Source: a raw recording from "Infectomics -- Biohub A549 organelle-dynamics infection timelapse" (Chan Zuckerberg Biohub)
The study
Live A549 human lung adenocarcinoma cells carrying fluorescent reporters were filmed in 3D on Mantis, a correlative label-free and light-sheet microscope, in three conditions: uninfected, dengue virus (MOI 5) and Zika virus (MOI 5), with 81 fields each, one well per condition for this marker.

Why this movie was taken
It is one field of the uninfected control (no virus or vehicle added), collected for comparison with the infected wells; nobody chose it for what it shows, and it may be uneventful. Left: fluorescence, green = CAAX-mScarlet (plasma membrane), magenta = H2B-IFP (nucleus). Right: label-free phase of the same field, one plane. No channel reports infection. 11 frames, 120 min apart, from 5 h to 25 h after the other wells were infected (taking the archive's 'hours post perturbation' as the first frame). 0.260 µm per pixel. Fluorescence is a projection that may not span the full cell depth, shown at gamma 0.7 and fixed contrast; the brightest parts can saturate. No bleaching, drift or focus correction was added. Fields of one well can overlap, so they are not independent replicates.

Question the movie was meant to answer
How do the shape, arrangement, number and nuclei of uninfected A549 cells behave over these 20 h, as a baseline for the infected wells?

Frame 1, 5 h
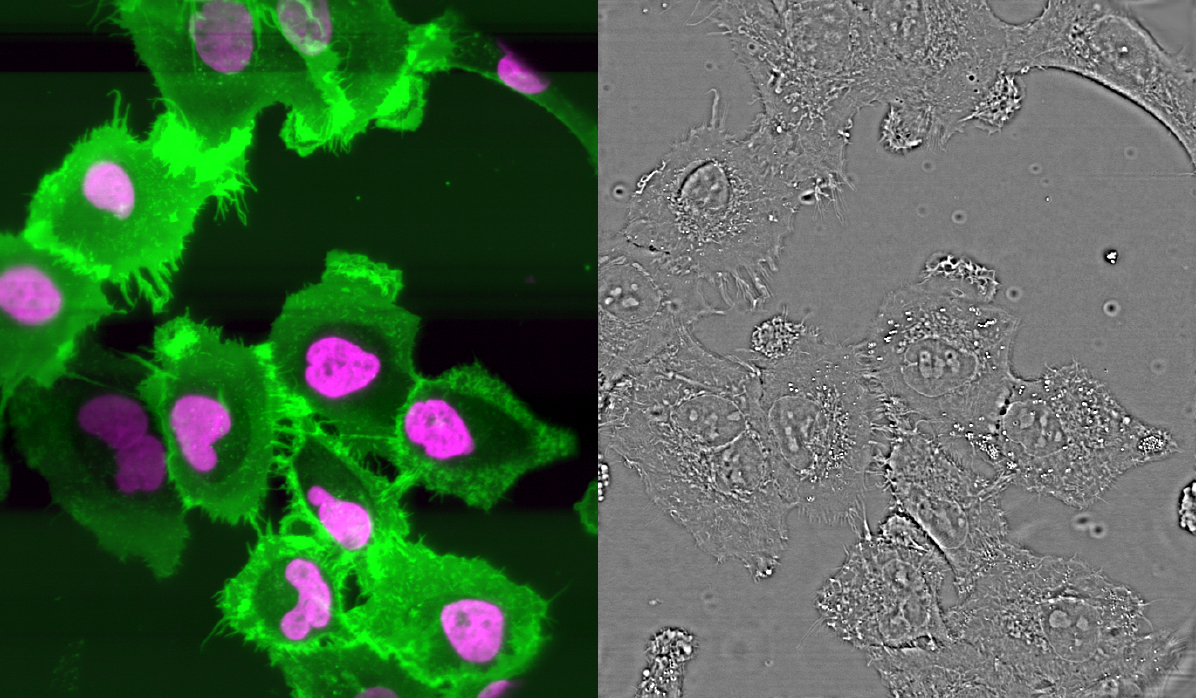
These are A549 cells, a lung adenocarcinoma line with some alveolar type II character, growing as a sparse, loosely joined epithelial sheet. CAAX-mScarlet is held in the plasma membrane by a lipid anchor, so it brightens wherever membrane folds or overlaps. H2B-IFP sits in chromatin and reports nuclear shape and any mitotic condensation. Such cells normally crawl by actin-driven protrusion, adhere to neighbours and divide roughly once a day. The film asks how much they move, reshape and multiply without virus, as a baseline for the dengue and Zika wells.

At 5 h the cells are well spread and in interphase: no chromatin is condensed, and nucleoli show in phase and as gaps in the H2B. They border a large cell-free space, and several push into it with folded, membrane-rich ruffles, most clearly the central cell, suggesting active motility. Fine spikes fringe other edges, either filopodia or retraction fibres left by withdrawing edges; one frame cannot separate them. Between neighbours, thin processes bridge and interdigitate, so contacts are still loose. Several nuclei are indented or lobed, and one dim cell seems to have two, or one deeply cleft. With no virus present, this irregularity belongs to the line's baseline. The granules around nuclei are probably lysosomes, lipid droplets or lamellar bodies.

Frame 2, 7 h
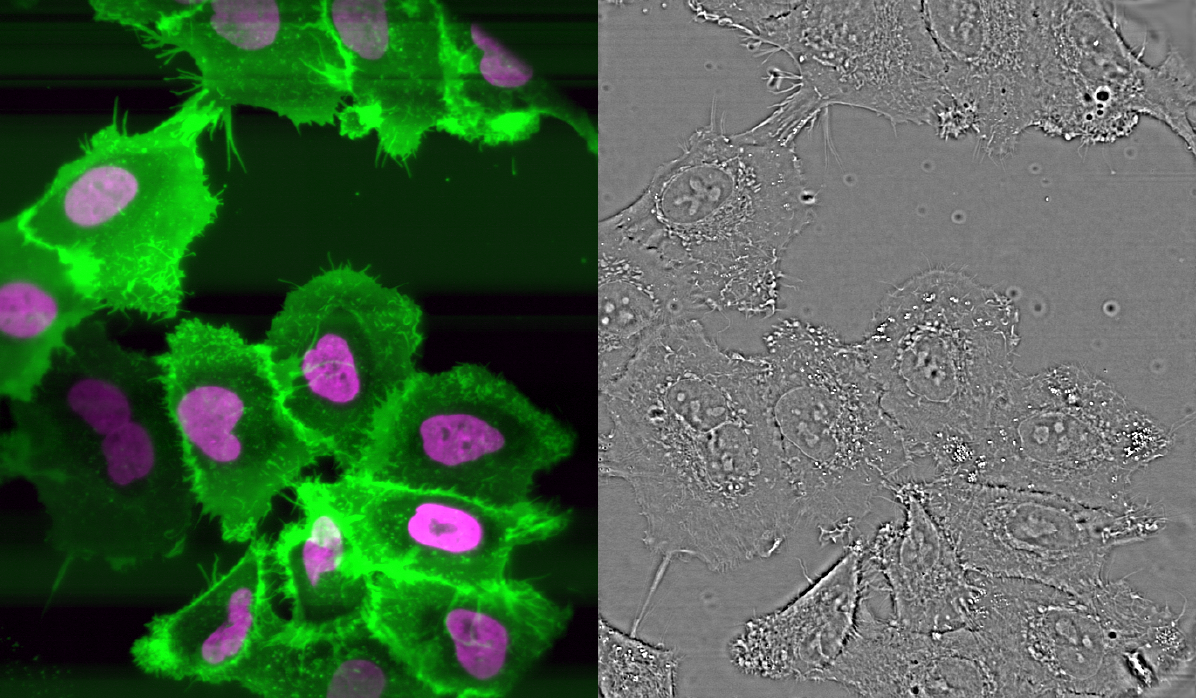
A fast migrant joins the lower group while the other cells keep crawling and exchanging contacts; no chromatin is condensed. The cell with the brightest H2B was out of view at 5 h, with at most a ruffled edge showing, and now lies wedged among the lower cells. Its nucleus has therefore travelled at least 40 µm in two hours, and an overlapping field of the same well shows a lone spindle-shaped cell arriving over about 65 µm. Crossing open substrate, with few neighbours to hold it, probably allows such speed. It has displaced the lower cells, whose nuclei have shifted and reshaped around it; two-hour gaps leave some of their identities uncertain.

The central cell has lost its folded ruffle and instead carries a broad, thin lamella fringed with fine filopodia. Its front has hardly advanced, so ruffling here did not produce lasting migration. Its nucleus has turned and narrowed, with membrane folds crossing it, probably through changing cytoskeletal forces.

The upper-left cell and its neighbour have pulled apart, reducing a broad, CAAX-bright overlap to a narrow neck of strands; the long spikes left there are probably retraction fibres. The stretched upper-right cell has shortened and broadened, ruffling into the gap. The dim cell still holds two abutting nuclear bodies, making binucleation more likely.

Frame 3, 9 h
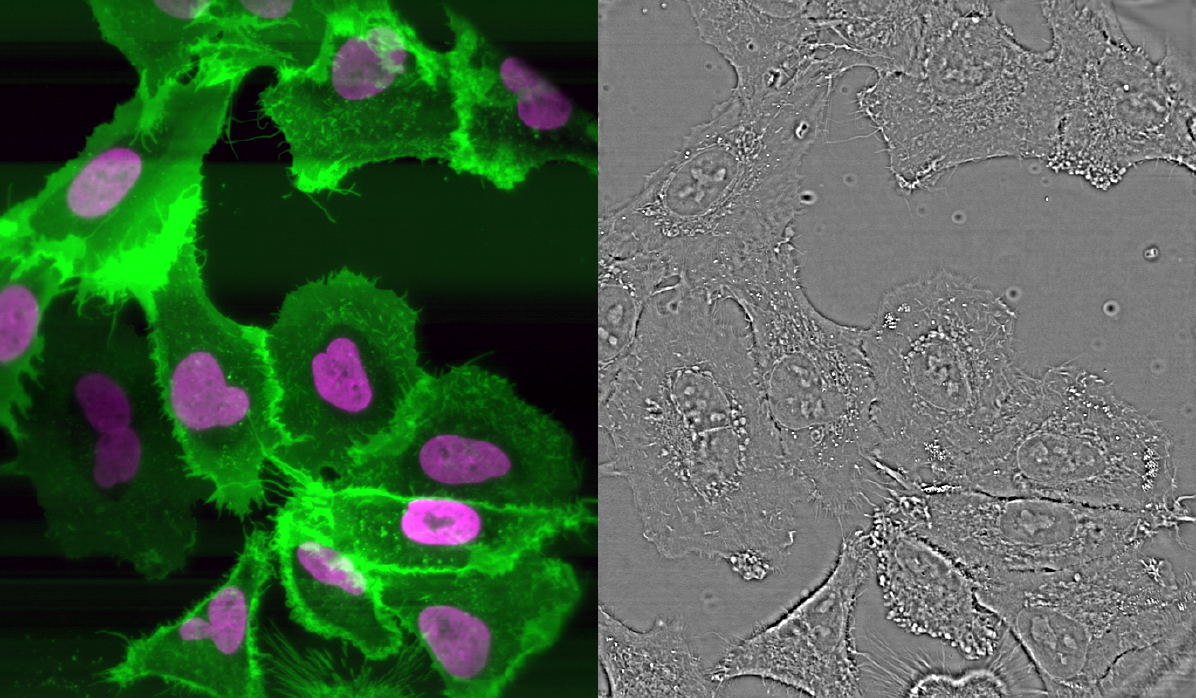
The cells are rebuilding contacts around the gap. The upper-left cell now broadly meets its upper neighbour again, so the separation at 7 h was reversible. The cell with the deeply notched nucleus has extended up to meet it, and CAAX is brightest where they join, probably from overlapping, folded membrane. That cell's smooth, concave free edge, continuing to the central cell, suggests contractile tension. The upper middle cell has advanced into the gap with its nucleus, while the central cell's front has again hardly moved.

At the lower edge, one cell has drawn in, leaving a dense fan of probable retraction fibres around a rounded, high-contrast border in phase. This could be mitotic rounding, but its chromatin lies out of view, so simple retraction is equally possible. No visible chromatin is condensed. Nuclear lobes have sharpened in the notched nucleus and in the now triangular cell, suggesting that nuclei deform as cells reshape. The dim cell's two nuclear bodies remain together.

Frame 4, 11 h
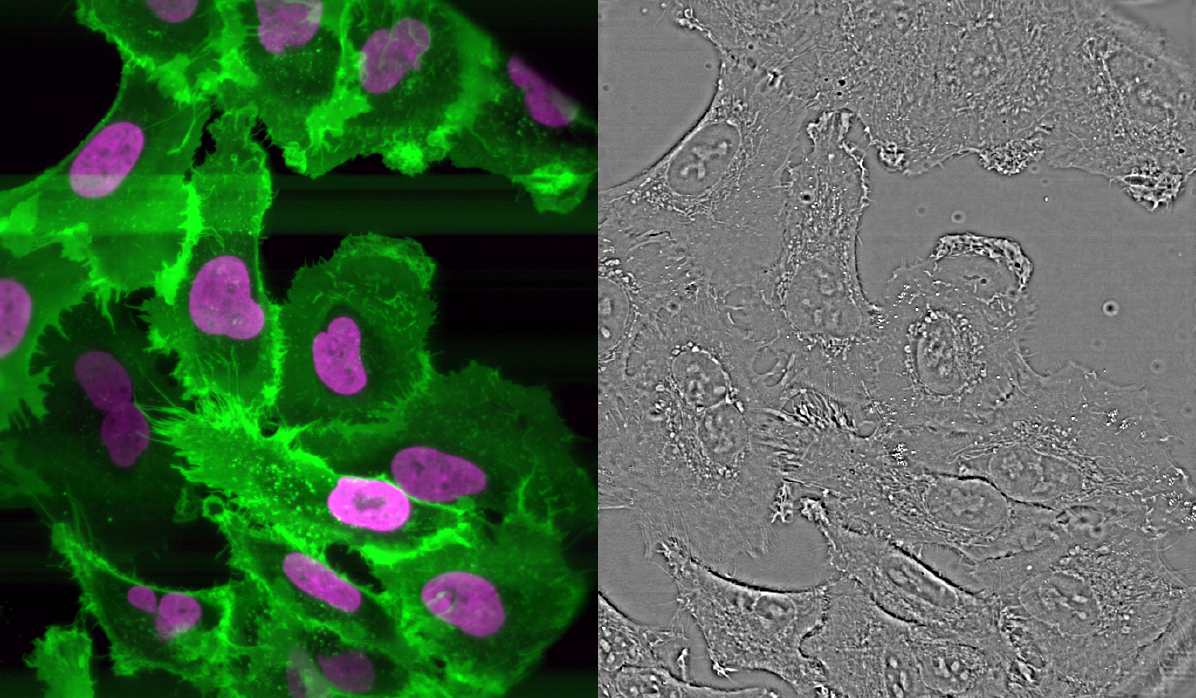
The cell with the notched nucleus is now truly migrating: its nucleus has followed the arm it extended earlier, moving about 25 µm along the gap's left border. Adhesion at the front and contraction behind probably pull it forward. Its broad CAAX-bright overlap with the upper-left cell has narrowed to a band, and its concave free edge has straightened. The cell with the brightest H2B is also on the move, shifting its nucleus about 20 µm and spreading a spiky lamella into the space beneath the notched-nucleus cell. Its CAAX puncta may be endosomes.

The central cell's front finally advances about 8 µm beneath a fresh ruffle, with little nuclear movement. The upper cells have largely closed the cleft beside the upper-left cell.

At the lower edge, the retraction-fibre fan is gone and two close, similarly dim nuclei lie there, favouring mitosis at 9 h, though unseen chromatin leaves migration from outside possible. The triangular cell's small nuclear body stands farther out but is still joined to the nucleus by a thin H2B neck, so it is more likely a lobe than a micronucleus. The dim cell's nuclei remain paired.

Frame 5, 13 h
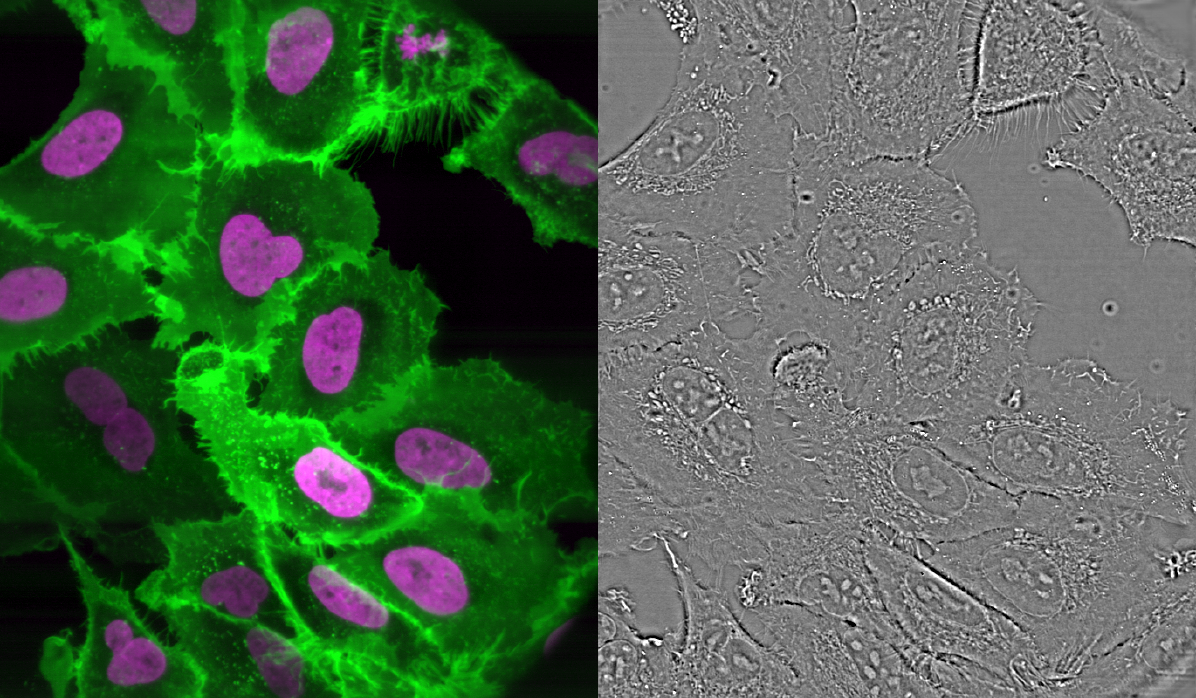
The first clearly visible mitosis has begun: the upper cell bordering the gap has condensed its H2B-labelled chromatin into a small, irregular cluster, probably prometaphase or metaphase. Its body has drawn in behind a sharp phase border, leaving dense radial CAAX-positive retraction fibres. In other epithelial cells such fibres keep the footprint of the interphase cell and guide the daughters as they respread [PMC7614879]. This resembles the lower-edge cell at 9 h, strengthening the mitotic reading there. Two similarly dim nuclei now lie farther apart in that region and may be its daughters, though their identities are uncertain.

The cell with the notched nucleus has carried its nucleus about 14 µm farther and turned its narrow arm into a broad lamella, closing the cleft to the central cell. That cell has lost its ruffle and drawn its upper front back slightly; its nucleus is wider and smoother. The brightest-H2B cell advances behind a cup-shaped ruffle, possibly macropinocytic. The triangular cell's small nuclear body abuts the main nucleus again, as expected of a lobe.

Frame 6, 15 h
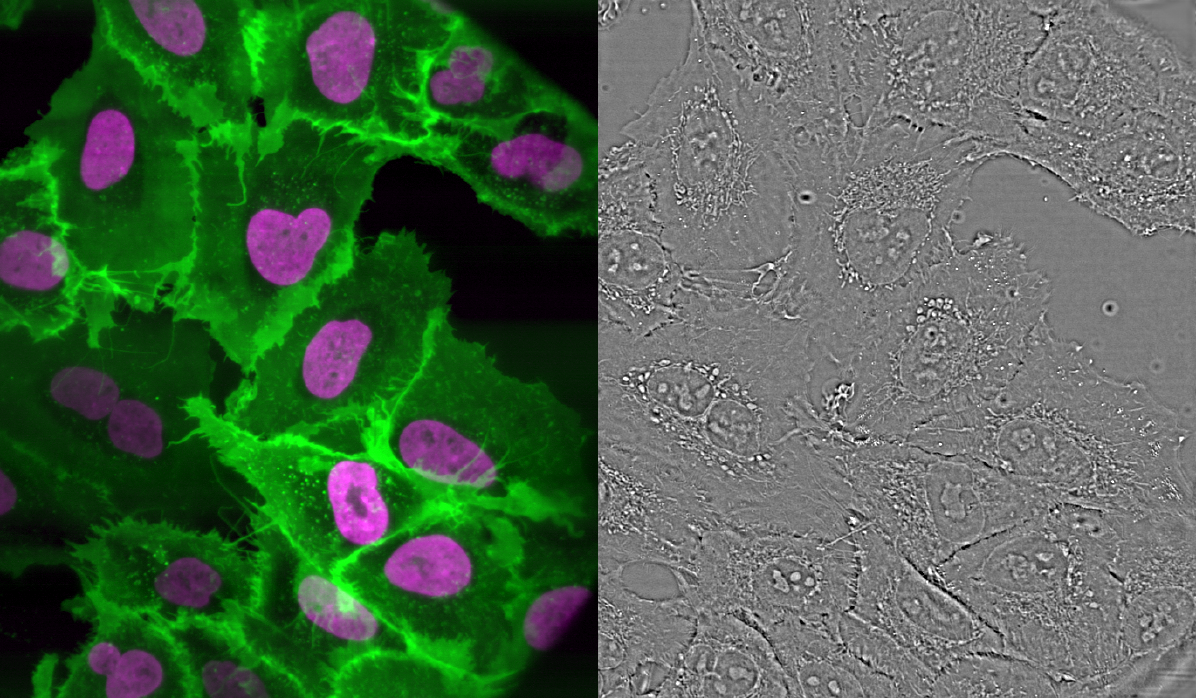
The upper cell has left mitosis: its chromatin has decondensed, its radial retraction fibres are gone and flat cytoplasm covers its old footprint, as expected once adhesions rebuild. Division itself is not resolved. Its site holds one small, lobed nucleus with about 60% of the H2B signal the cell carried before mitosis, which fits a single daughter better than failed segregation. The second daughter is not identified: the neighbouring cell's two-lobed nucleus was already there at 13 h, and only a dim sliver of H2B at the upper edge, about 19 µm away, is a candidate.

The brightest-H2B cell has reversed: its cup-shaped ruffle is lost, its front has narrowed to a pointed, spiky process and its nucleus has moved back about 8 µm. The ruffle therefore did not produce lasting advance. The dim cell has spread into part of the vacated space, with no CAAX border between its nuclei, strengthening binucleation.

The central cell has pushed its lamella into the gap while its nucleus barely moved. The notched-nucleus cell has turned toward the gap, while strands, probably retraction fibres, span the loosened contact between the upper-left and left cells.

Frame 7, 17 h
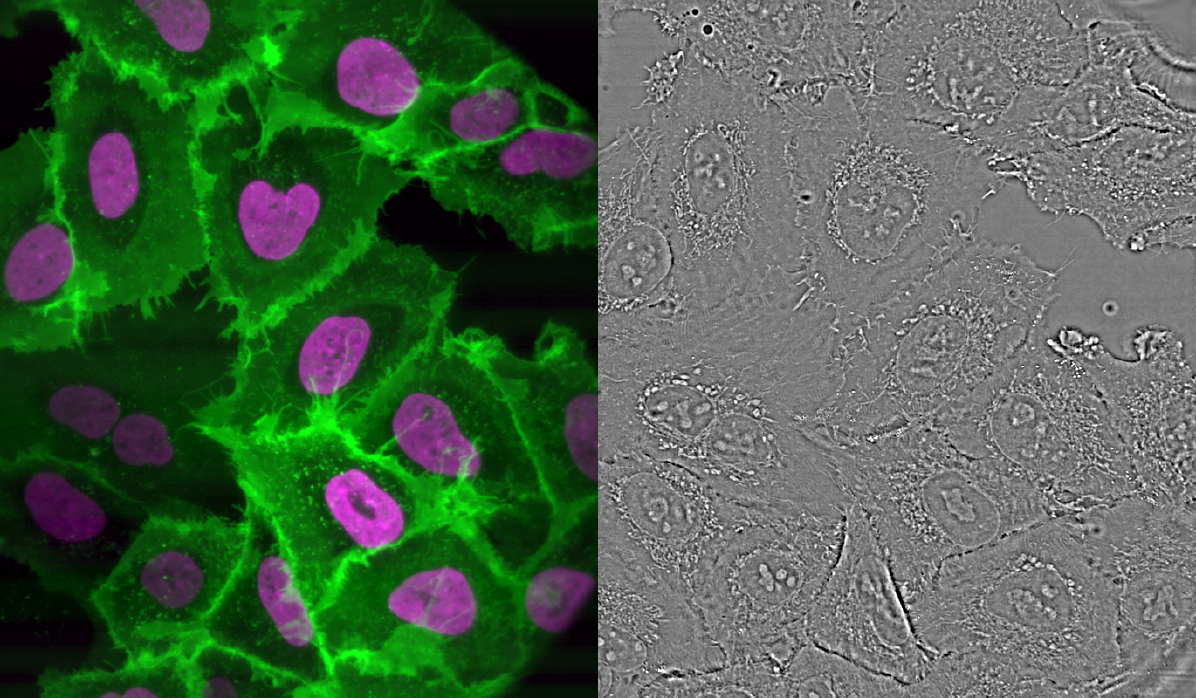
The sheet is closing its gaps by migration and spreading, and the two nuclei gained at the sides come from cells crawling in. No nucleus in the fluorescent view is condensed, but at the upper-right edge phase shows a sharp rounded border with radial fibres, like the mitotic footprint at 13 h. An overlapping field of the same well shows condensed chromatin there, so another cell is dividing just beyond this view. From the left, a cell has carried its nucleus more than 10 µm inward, and phase shows that the small hole beside it is now covered. From the right, another has met the lower-right cell along a new CAAX-bright border, displacing its broad lamella. Both cells now raise folded ruffles at the main gap, which narrows from below as the upper-right cells and the notched-nucleus cell advance.

The notched-nucleus cell has drawn in its lower tail and shifted its nucleus about 7 µm upward; the notch is deeper, so its deformation persists. The upper-left cell has withdrawn its left lamella, opening new space above. In the lower group, one nucleus has narrowed, probably squeezed as its cell becomes wedged between neighbours.

At the upper right, nuclear outlines have smoothed, as expected after mitosis, but a second daughter still cannot be identified.

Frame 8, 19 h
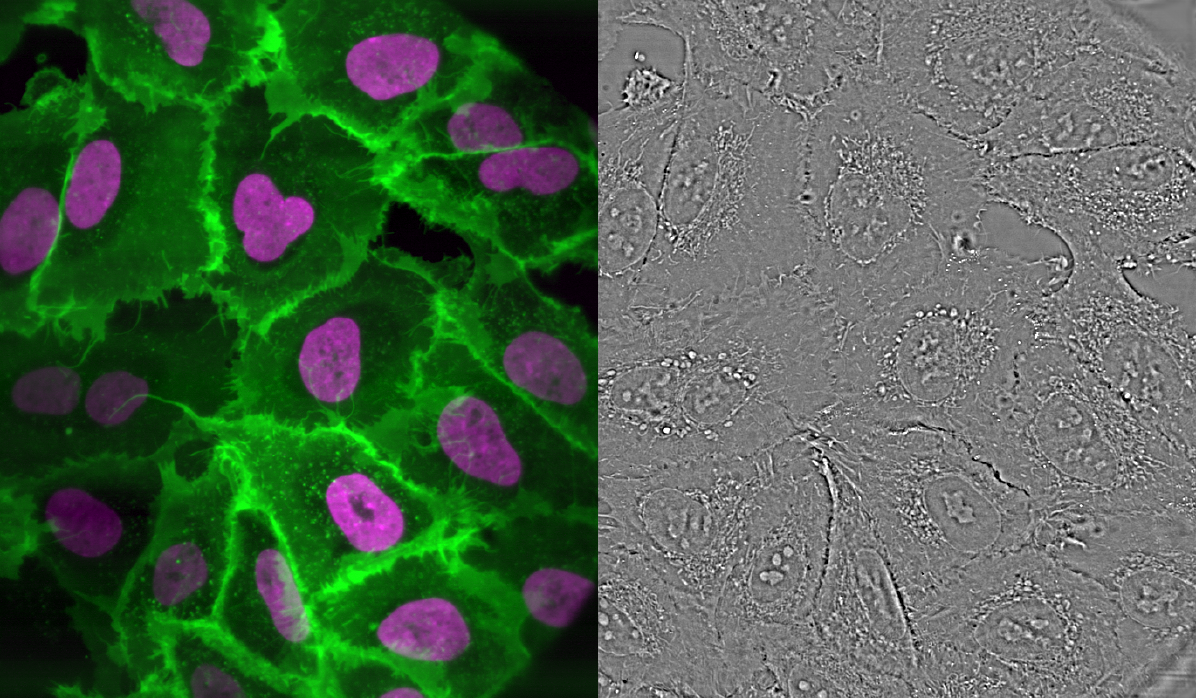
The sheet has nearly sealed the main gap by migration and spreading, with no condensed chromatin to suggest division. The cell entering from the right has carried its nucleus fully into view and spread up to the upper cells, splitting the opening into small residual holes. The folded ruffles present at 17 h have given way to flat lamellae, so here ruffling did precede real advance. The lower-right nucleus has shifted about 12 µm sideways, while the central cell again extends its front with little nuclear movement. The remaining hole's smooth concave edge suggests tension, perhaps actomyosin-driven, though actin is unlabelled.

The notched nucleus has become three-lobed without travelling far, probably through changing cytoskeletal forces. The upper-left cell has moved its nucleus against the left cell's border and broadened its contact with the notched-nucleus cell. The dim cell's nuclei have shifted together and separated slightly, with no clear CAAX border between them, so binucleation remains likely. A thin process from the brightest-H2B cell's border now overlies that cell, probably a retraction fibre or protrusion.

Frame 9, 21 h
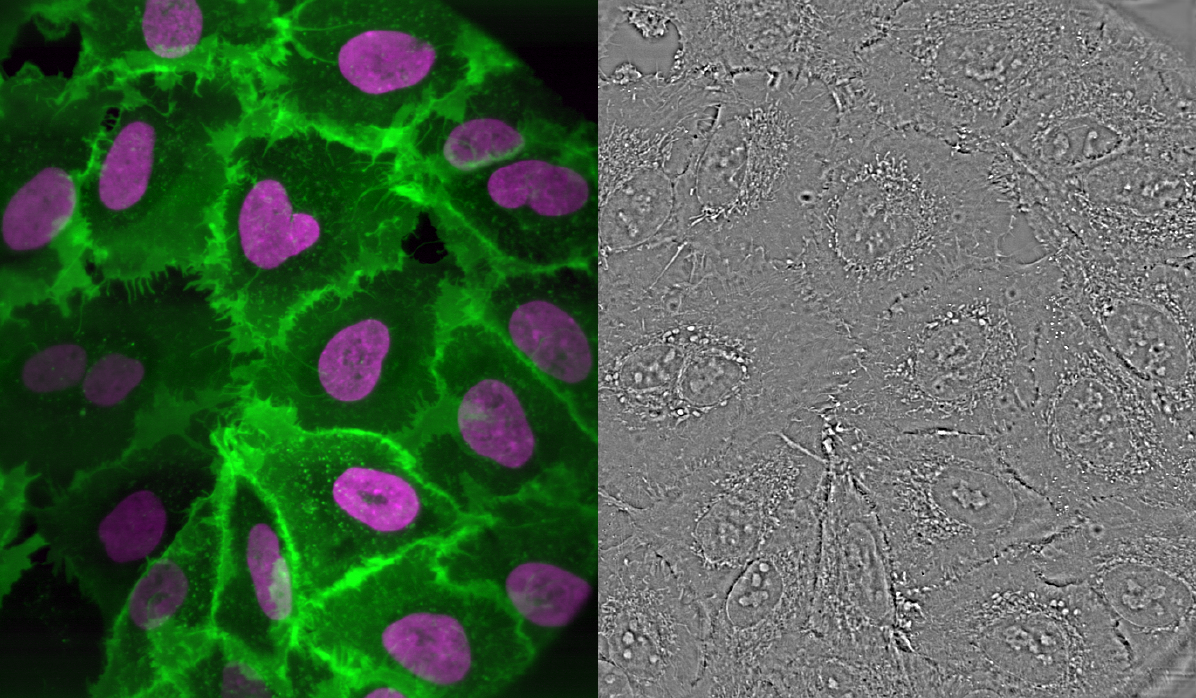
The cells are finishing closure and shifting to rearrangement within a nearly continuous sheet, again with no condensed chromatin. One residual hole beside the upper-right cells has shrunk and the other is covered. Closure is not one-way, though: the upper-left cell has carried its nucleus about 10 µm away from the left cell, and their straight CAAX ridge has broken up, leaving a small hole crossed by strands, probably retraction fibres.

The notched nucleus has gone from three lobes to a heart shape, so one indentation relaxed while the deep notch persisted. The dim cell's nuclei nearly abut again, still moving together. The thin process over them has gone, so it was transient; the brightest-H2B cell instead raises a spiky ruffle at that corner.

In the lower group, two nuclei have moved closer while the wedged nucleus stays narrow, suggesting crowding. The CAAX-dark lower-left area holds a nucleated cell in phase, probably one expressing little of either reporter, so darkness alone does not prove a gap.

